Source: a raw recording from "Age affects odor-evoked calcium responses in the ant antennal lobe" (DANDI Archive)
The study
The authors image odour-evoked calcium signals in the antennal lobe of living clonal raider ants (Ooceraea biroi), comparing ants about two weeks old (nurse-like) with ants about two months old (forager-like). Ants receive five general odorants, two alarm pheromones or paraffin oil solvent; odours are at 3% or 48%.

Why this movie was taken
It is one trial of many, not chosen for what it shows, and may be uneventful. A 15-day-old worker receives 3% propionic acid, a general odorant, triggered from 2.4 to 7.4 s. GCaMP6s reports calcium in Orco-positive olfactory sensory axons in the glomeruli. Two-photon imaging of the right antennal lobe; up is lateral, right is anterior (the picture may be rotated or mirrored). Top row: mean of 4 planes, 25-70 µm deep; bottom row: mean of 4 planes, 85-130 µm deep, with separate contrast. Left: fluorescence. Right: dF/F against the first 3 volumes; dark grey is no change, brighter a rise, black a fall. 40 volumes, 1.21 s apart, 0 to 47.18 s; 0.385 µm per pixel. Only 8 of 33 planes are used, so some glomeruli are missed. Planes are aligned in x and y only: depth shifts can cause flicker or lobe-wide mottling, and bleaching slow dimming; neither is corrected.

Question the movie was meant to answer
Does calcium in the glomeruli change around the odour stimulus, and if so where, when and for how long?

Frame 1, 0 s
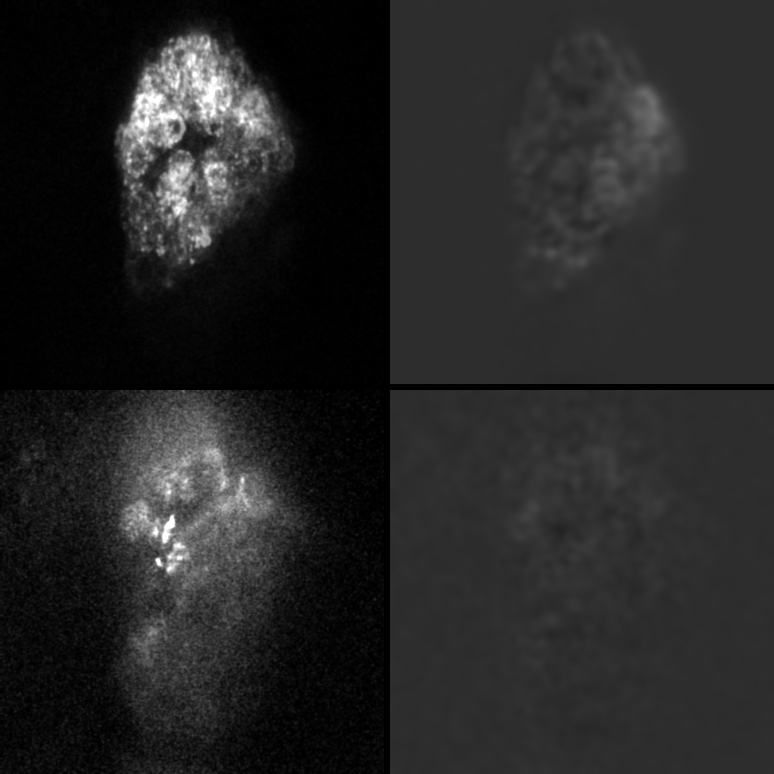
The axon terminals of Orco-positive olfactory sensory neurons fill this antennal lobe, and before the odour they are unstimulated, with only tonic calcium. In insects, an odorant opens receptor-Orco cation channels in the antenna. The resulting spikes travel to the lobe, where calcium enters the terminals and drives transmitter release onto projection neurons and local interneurons. Axons sharing a receptor generally converge on one glomerulus, so GCaMP6s reports sensory input as a map of glomeruli.

In the shallow planes, resting fluorescence outlines tightly packed, rounded glomeruli around a dark centre, probably neuropil or tracts lacking Orco axons. Deeper, the lobe is dim apart from a few glomeruli and small intense profiles, perhaps axon bundles cut in cross-section.

The lobe is not at a steady baseline. Most shallow glomeruli start a little high, by about 7% on average and over 30% along the anterior-lateral edge, while the deep map is nearly flat. Since this volume is part of its own baseline, that could be spontaneous activity or slight movement, not an odour response.

Propionic acid at 2.4 s will test which glomeruli are recruited. In flies, acid-sensing neurons use ionotropic receptors with Ir8a, not Orco [PMC8635857], so a sparse or absent response here would not mean the ant fails to smell it.

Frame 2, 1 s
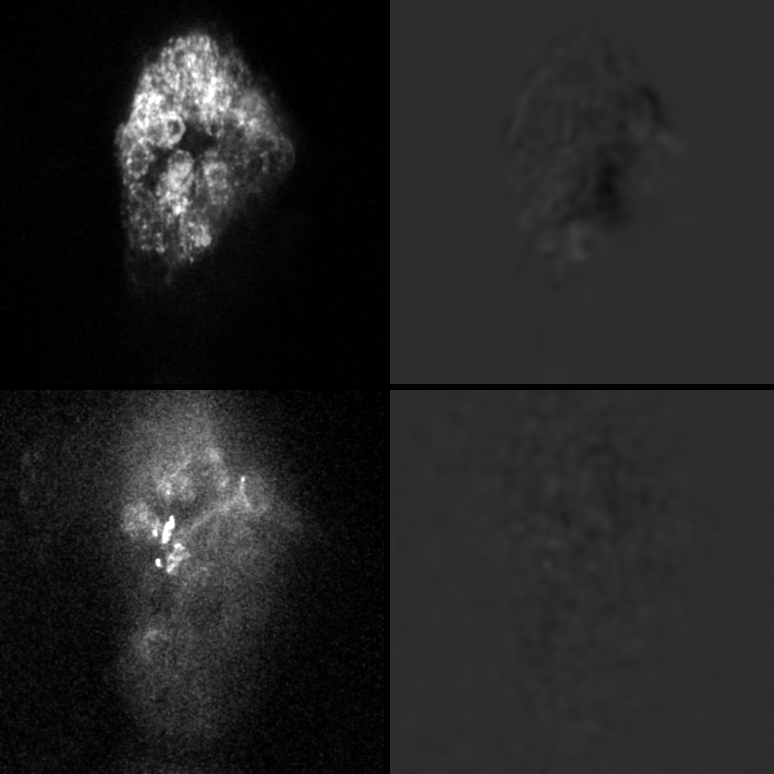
The sensory axons are still unstimulated, because the odour valve does not open until 2.4 s, so this change is part of the lobe's pre-odour variation and not a response. In the shallow planes, the anterior-lateral edge loses its rise of over 20% and returns to about baseline, the central-anterior glomeruli fall from about 16% above to 15% below it, and a small medial patch sits faintly above. The deep dF/F map stays almost flat.

Part of the reversal is arithmetic: both volumes belong to the three-volume baseline, so a high first one pushes the second low. The terminals could also be clearing calcium after brief spontaneous firing. A small movement or tilt of the anterior edge is another possibility, because fine structure there changes a little more than elsewhere. The deep axon strand and the intense profiles keep their form, so these planes give no sign of a lobe-wide depth shift yet.

An odour response should therefore exceed these swings, fill whole glomeruli and last over several volumes.

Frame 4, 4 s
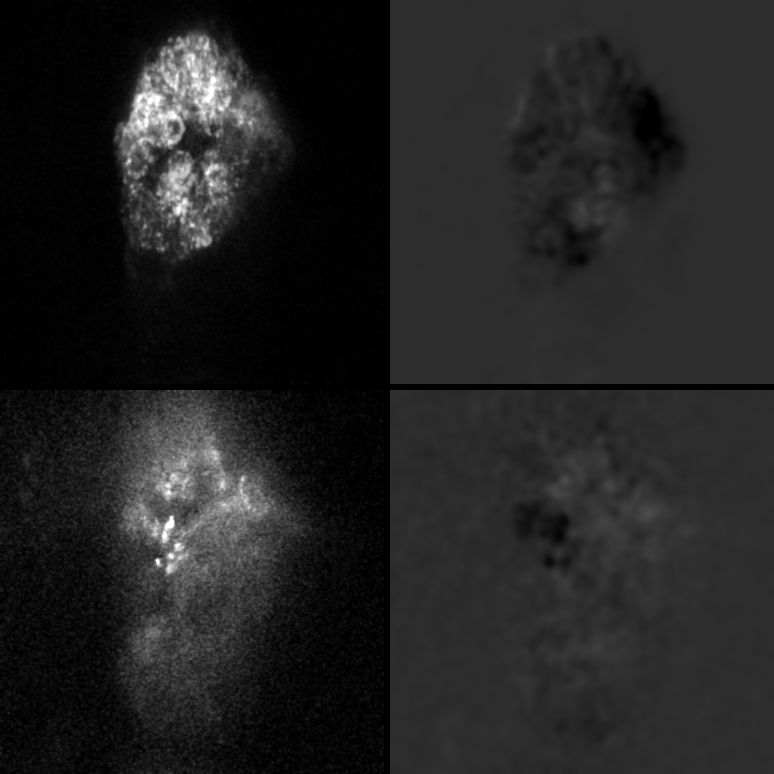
No glomerulus shows a convincing excitatory response about 1.2 s into the odour pulse, although the deep neuropil along the anterior axon strand brightens by roughly 15%. That is the right time for odour-driven calcium entry. However, a posterior patch and the intense profiles beside it darken in the same volume, and the profiles briefly shrink by about a third, so those deep axons have probably moved within the living head, through muscle or haemolymph movement.

In the shallow planes, the anterior-lateral glomeruli are already over 20% below baseline at about 2.4 s, as the valve opens and before odour could plausibly act, and they stay low. Part of that depth comes from the high first volume in their baseline. The medial edge also dims, while the central-anterior glomeruli rise faintly.

Odour could still be suppressing tonic firing, or GABAergic interneurons could be reducing calcium entry into terminals, as in flies [PMC4994068]. The late deep drop leaves that open, but the early shallow one argues against it as the main cause.

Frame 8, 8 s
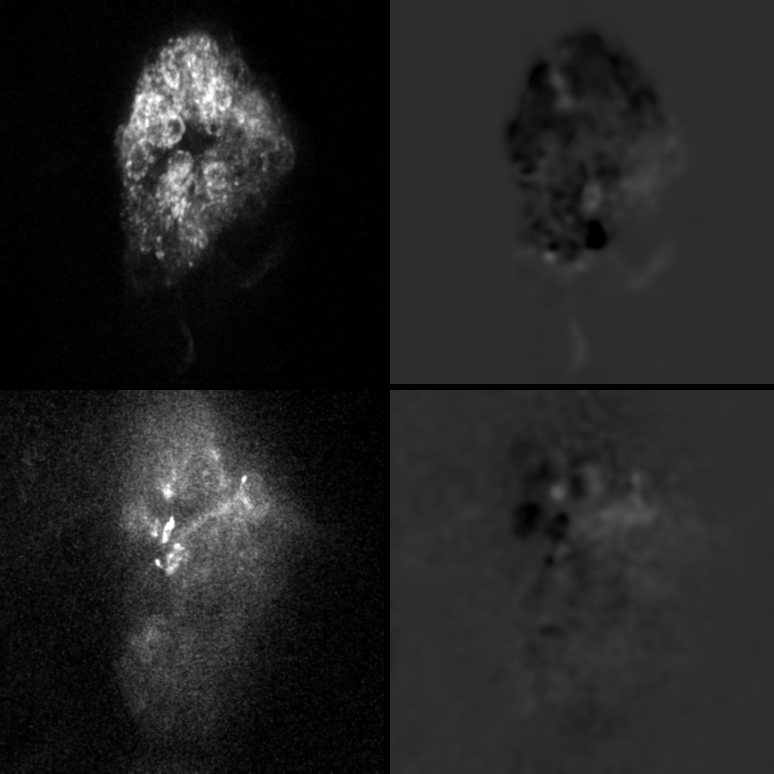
Two sets of sensory axons rise during the odour pulse and are candidates for a weak response to propionic acid, but movement of the brain complicates both. The deep neuropil along the anterior strand stays about 10-20% above baseline from 4 to 8 s, spanning the pulse. In the shallow planes, central-medial glomeruli rise, peak near 6 s at up to about 28%, weaken by 7 s and shrink to a small spot about 1 s after the valve closes. A compact deep profile farther posterior jumps by about 25% at 7 s. Calcium entry into Orco axon terminals could produce these gains. However, the central-medial patch changes outline between volumes and borders an equally strong dark patch, as displaced tissue would.

The anterior-lateral glomeruli are dark, partly recover at 6 s, darken again at 7 s and are much closer to baseline by 8 s, which argues against sustained odour-evoked inhibition. Thin curved strands outside the lobe, perhaps tracheae or nerve fibres, show faintly at 5 s, return at 7 s and are clear by 8 s as the deep strand sharpens, suggesting a larger depth shift. The posterior-lateral glomeruli begin to dim at 8 s, yet keep most of their fine structure, so reduced calcium there is not excluded.

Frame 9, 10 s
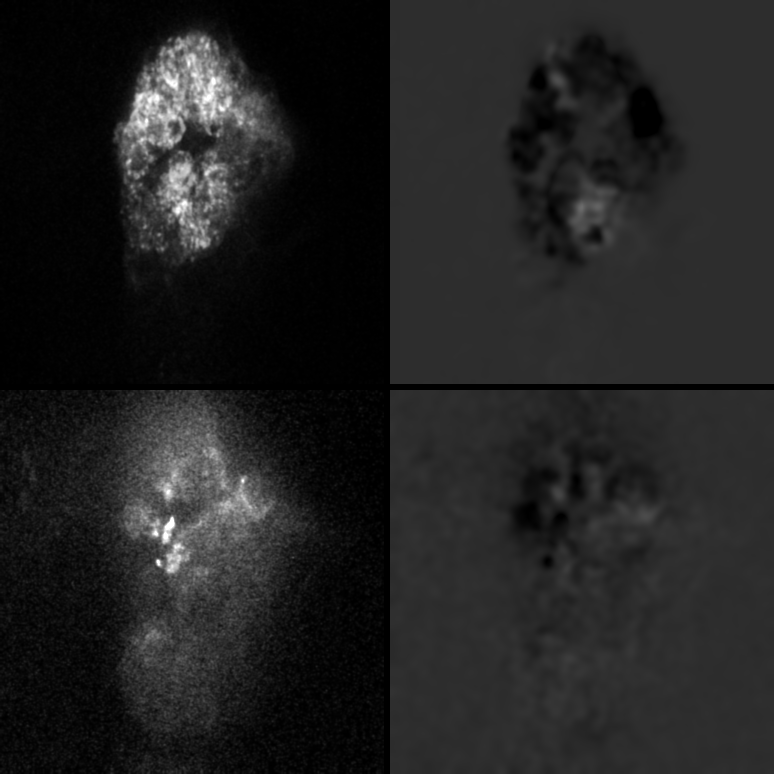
The medial edge of the lobe has probably swung partly back, while the rest has not returned to its baseline position. Within one volume the curved strands outside it almost vanish, the deep anterior strand blurs and loses some of its rise, and the intensely dark medial spot shrinks. The anterior-lateral glomeruli drop far below baseline, as at earlier moments in the pulse. These fast reversals fit tissue sliding through the sampled depth better than terminals changing their calcium.

A slower change joins them: the loss in the posterior-lateral glomeruli spreads, about 2 s after the valve closed, although their fine structure still resembles the baseline. Beside them, a compact lateral spot that began to brighten at 8 s is now about 20% above baseline.

The central-medial glomeruli rise again, over a wider patch than at 8 s. Sensory axons might still hold raised calcium, from lingering odour or slow GCaMP6s decay, or fire after odour offset. However, a patch that returns as the edge moves, beside a dark core, could equally be displaced bright neuropil. The compact deep profile stays only weakly raised.

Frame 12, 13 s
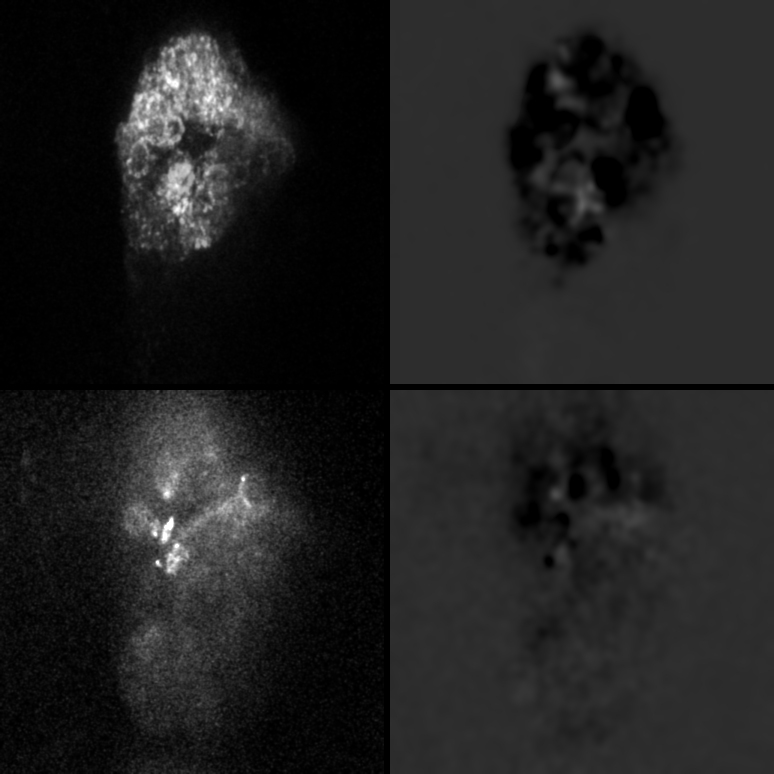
The lobe keeps shifting while a widespread shallow loss builds. The curved strands outside it reappear at 11 s and are gone by 12 s, so movement has not stopped. From 12 s the dimming spreads and deepens: two dark spots anterior to the central-medial patch merge into one large loss by 13 s, and the medial edge falls too. The dark centre widens, and by 13 s the deep anterior strand looks crisp while new losses form an arch in the deep lateral neuropil. Calcium loss alone would not be expected to redraw anatomy.

Yet the posterior-lateral glomeruli, now about 25% down, keep most of their texture. Their loss began near 8 s, soon after the valve closed, so lower tonic firing or inhibition of the terminals remains possible there, alongside bleaching and a small displacement.

The central-medial rise is its strongest so far at 11 s, then breaks into narrow streaks by 13 s, and its brightest point drifts laterally. A true response should fade within a stable glomerular outline, so this weakens it. The compact deep profile stays about 20% up at 11-12 s and is near baseline by 13 s, which could be a short burst in a few axons or a bright profile crossing the focus. The compact lateral spot stays raised.

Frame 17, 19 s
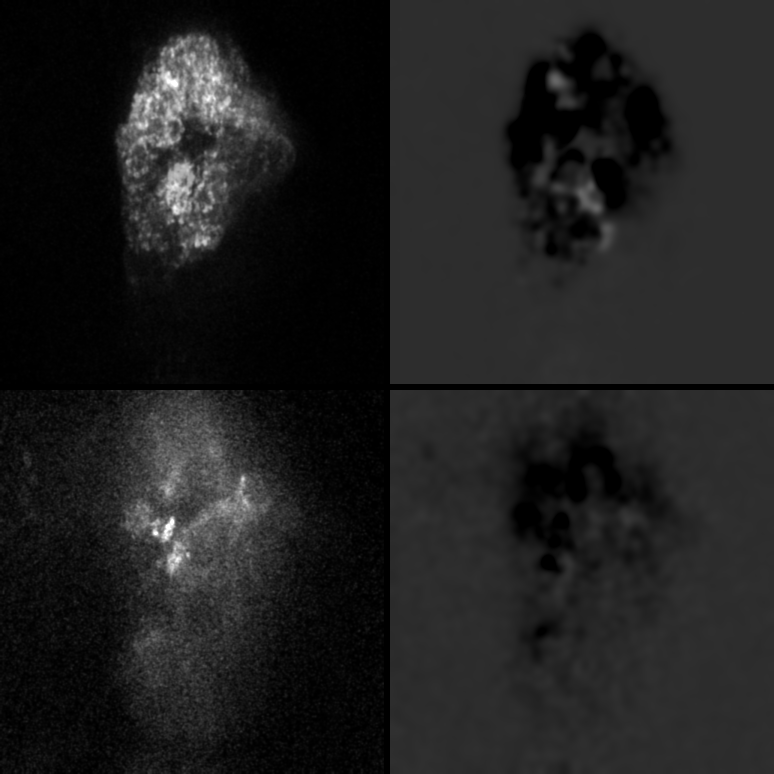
The lobe now sits away from its baseline position and jitters around it. Losses in the shallow lateral and posterior glomeruli merge and persist from 15 to 19 s, while a dark arch in the deep lateral neuropil enlarges at 17 s, shrinks at 18 s and enlarges again by 19 s; fine structure departs most from baseline in the same two volumes, 17 and 19 s. Muscle contractions or haemolymph pumping could drive this jitter. Bleaching may add slow dimming, but would not produce such patchiness.

One compact lateral spot, among glomeruli that have darkened, does not jitter. It first brightened near 8 s and now holds at about 30% above baseline. Such a smooth rise could be slow, lasting calcium in a few sensory axons, but it began after the valve closed, and its shape changed as it emerged, so a bright piece of neuropil drifting into focus is as likely.

The central-medial rise persists almost 12 s after the valve closed, longer than GCaMP6s decay alone should allow, and its brightest point has shifted by several micrometres. A rim along the lobe's anterior-medial edge brightens at 15 s, vanishes at 16-17 s and returns, as a shifting border would. Prolonged firing or inhibition of the sensory axons cannot be excluded.

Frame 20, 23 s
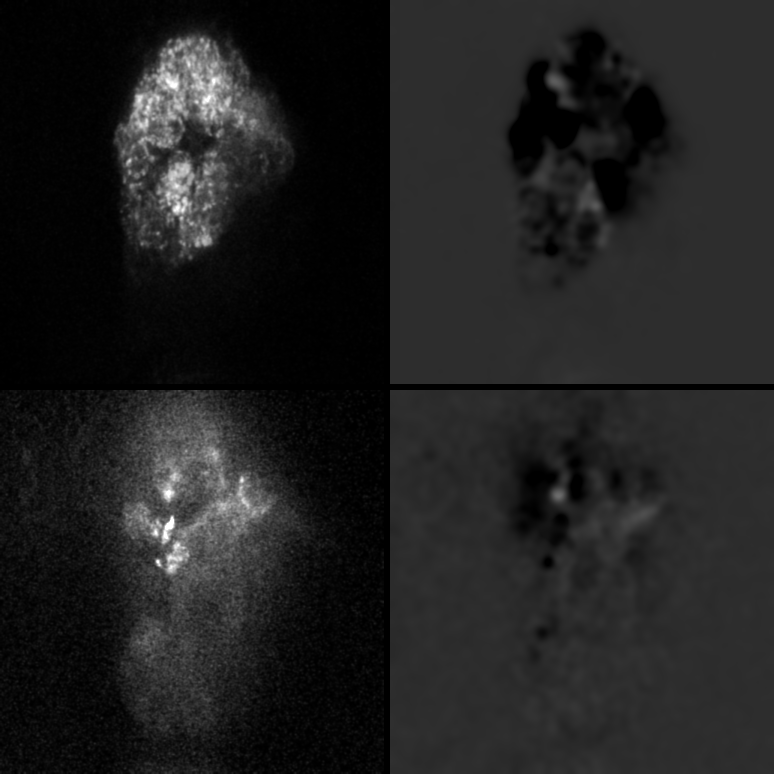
The deep part of the lobe makes another shift, mostly between 22 and 23 s. The dark lateral arch breaks up and weakens, while a compact posterior profile and the neuropil along the anterior strand rise above baseline by up to about 20%. The anterior strand's edges also look sharper, so newly focused axons probably explain the gain. Because the deep signal recovers by roughly 10% in one volume, bleaching cannot account for all of its earlier loss.

The shallow central-medial rise is broadest at 21 s, then narrows to a streak by 23 s as the dark area anterior to it expands. This opposite change in neighbours suits a moving glomerular border better than sensory calcium decaying more than 15 s after the valve closed. The compact lateral spot remains raised, by somewhat less than at 21 s.

The compact deep profile is the one that brightened from 7 to 12 s. Its return now, with the anatomical change and far too late for propionic acid, makes movement a likelier source of the earlier gain too, although spontaneous firing in a few sensory axons is possible on either occasion.

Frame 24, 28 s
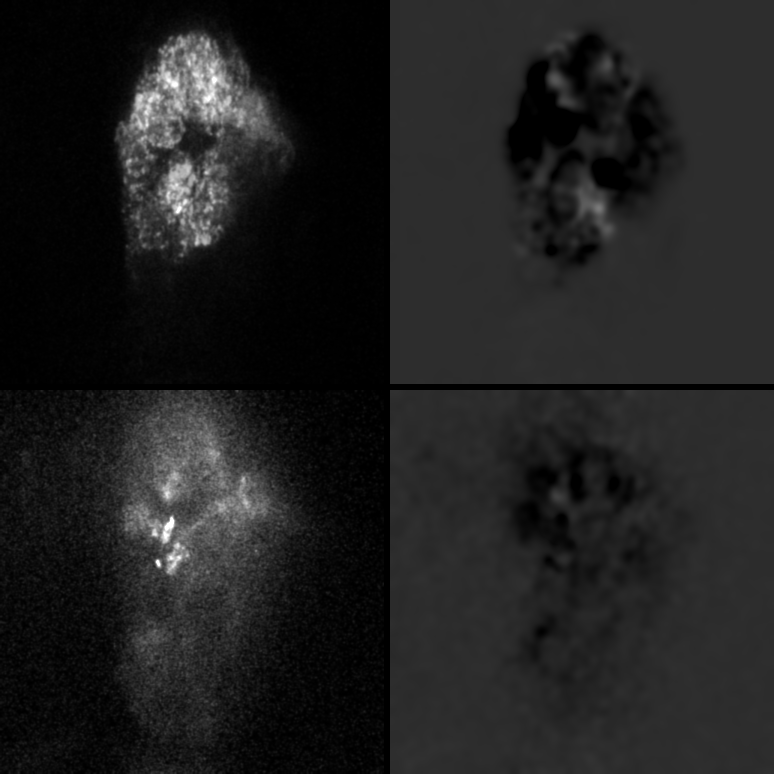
The lobe keeps moving back and forth in depth, and the sensory axons give no sign of a new odour response about 16–21 s after the valve closed. The deep anterior strand loses its rise by 24–25 s, regains it at 27 s and loses it again by 28 s, when the raw strand and the ring-like anterior glomerulus also blur. Faint strands reappear outside the lobe at 24 s and vanish by 25 s, as they did around 8–10 s. The deep posterior losses deepen at 25 s, then weaken by 28 s. Muscle contraction or haemolymph pumping probably drives these reversals.

The shallow central-medial rise re-expands from its 23 s streak while the dark area anterior to it shrinks, again the opposite change expected at a shifting border. Spontaneous axon firing cannot be excluded, but the deep gain I considered as possible firing at 23 s now looks more like movement. Shallow posterior losses persist throughout, suggesting the lobe stays displaced, perhaps with some bleaching.

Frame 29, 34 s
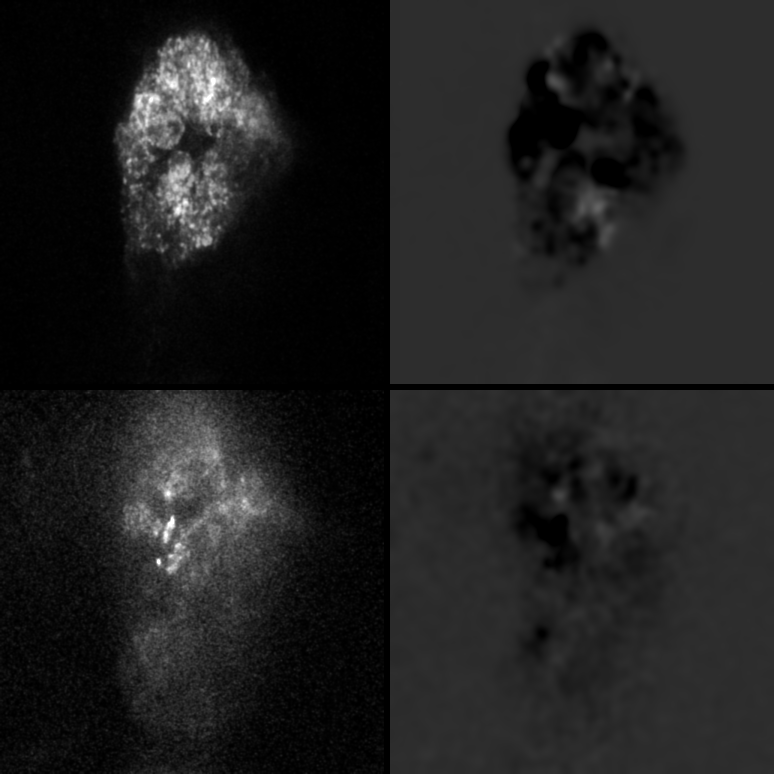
The medial and anterior parts of the lobe keep rocking through the sampled depth, and the sensory axons show no new response 22-27 s after the valve closed. At 29 and 31 s, thin strands appear outside the lobe while a dark patch opens at its medial end and the shallow central-medial rise narrows to a streak. At 30 s and again by 33-34 s, the strands fade, the dark patch weakens and the rise broadens. Glomerular calcium should not track non-neuropil strands, so this coupling strengthens the case that the rise is a moving tissue border. Haemolymph pumping or muscle contraction may drive the motion, though one volume per 1.2 s is too slow to give its true rhythm.

Other glomeruli move less. The posterior-lateral ones hold nearly constant fine structure yet stay about 25% down, so a settled displacement, bleaching or lower tonic calcium fits them better than rocking. The anterior-lateral glomeruli come back almost to baseline at 33 s, and the lateral spot that brightened from 8 s is fading slowly.

In the deep planes, the anterior strand brightens at 30 s, is near baseline at 31 s and rises again at 33 s. A spontaneous burst in its axons is possible, but similar gains came with earlier shifts.

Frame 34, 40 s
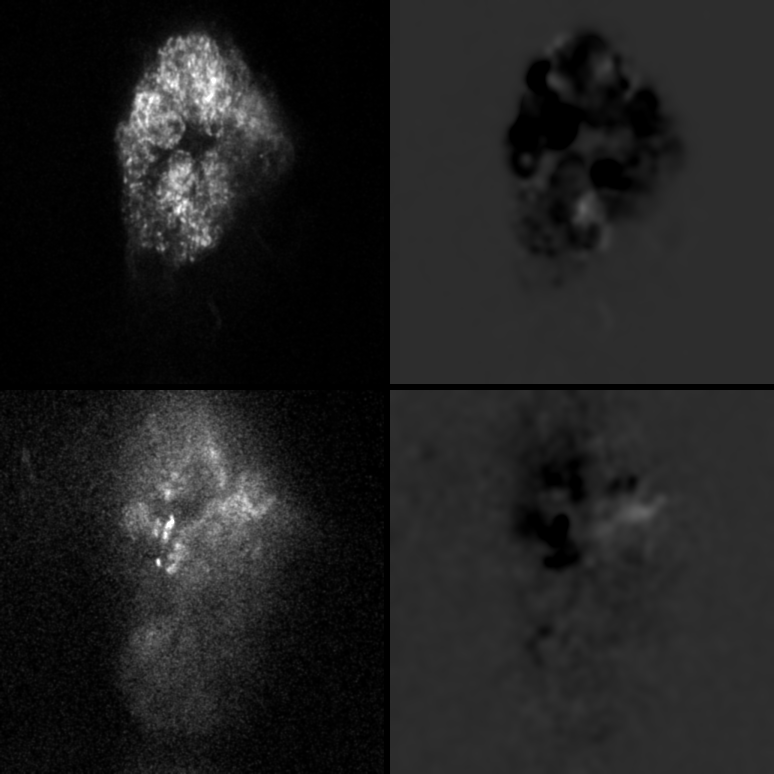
The lobe keeps rocking in depth 27–33 s after the valve closed, while sensory axons along the deep anterior strand gain signal more steadily than before. Their rise is faint through 36 s, then builds over 38, 39 and 40 s into a wedge reaching the anterior edge. Such a ramp could be spontaneous firing, and is far too late for propionic acid. However, the strand and a second one lateral to it sharpen by 40 s as the ring-like glomerulus loses its outline, so a slow drift bringing axon-rich tissue into focus is likelier.

In the shallow planes, strands outside the lobe and the dark medial patch return together at 35 s as the central-medial rise shrinks, supporting the moving-border reading. The rise stays weak at 36 s after both fade, so two alternating positions are too simple; slow drift probably underlies the faster rocking. It broadens by 39 s and contracts by 40 s, when a faint strand reappears. Shallow lateral and posterior losses persist, consistent with lasting displacement and perhaps bleaching.

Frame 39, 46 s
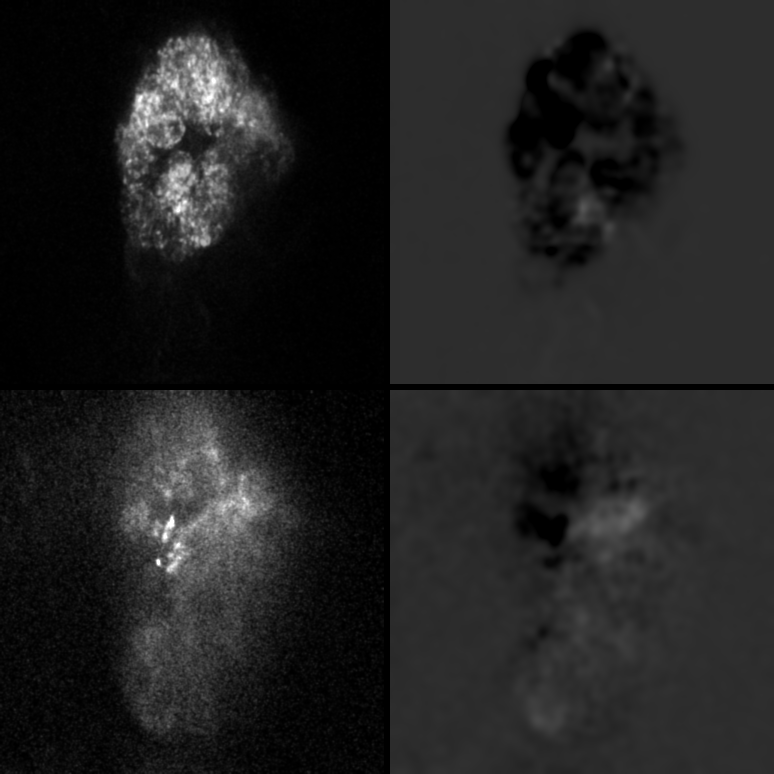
The lobe keeps moving through the sampled depth 33-39 s after the valve closed, and no set of sensory axons shows sustained excitation. The anterior-strand gain fades by 41-42 s, returns at 44 s, drops at 45 s and is broader and more diffuse at 46 s. The ramp I described at 40 s was therefore part of this fluctuation, not steady firing or simple drift.

The shallow central-medial rise broadens at 41 s, nearly disappears at 42 s, is strongest at 44-45 s, then shrinks as the medial end darkens. The curved strands outside the lobe show at 42 s, are absent at 44-45 s and return faintly at 46 s, so they again accompany the weak phases, as a border moving with the lobe would predict. The anterior-lateral glomeruli recover to about baseline at 41-42 s, and slightly above it at 44 s, before dimming again, so their long loss was reversible and not just bleaching.

At 46 s, a rounded deep medial-posterior area rises by up to about 20%, more than its slight gains near 5-10 s, and its border sharpens. Spontaneous firing is possible, but newly focused neuropil is likelier. Any weak response to propionic acid remains unresolved, and posterior losses persist.

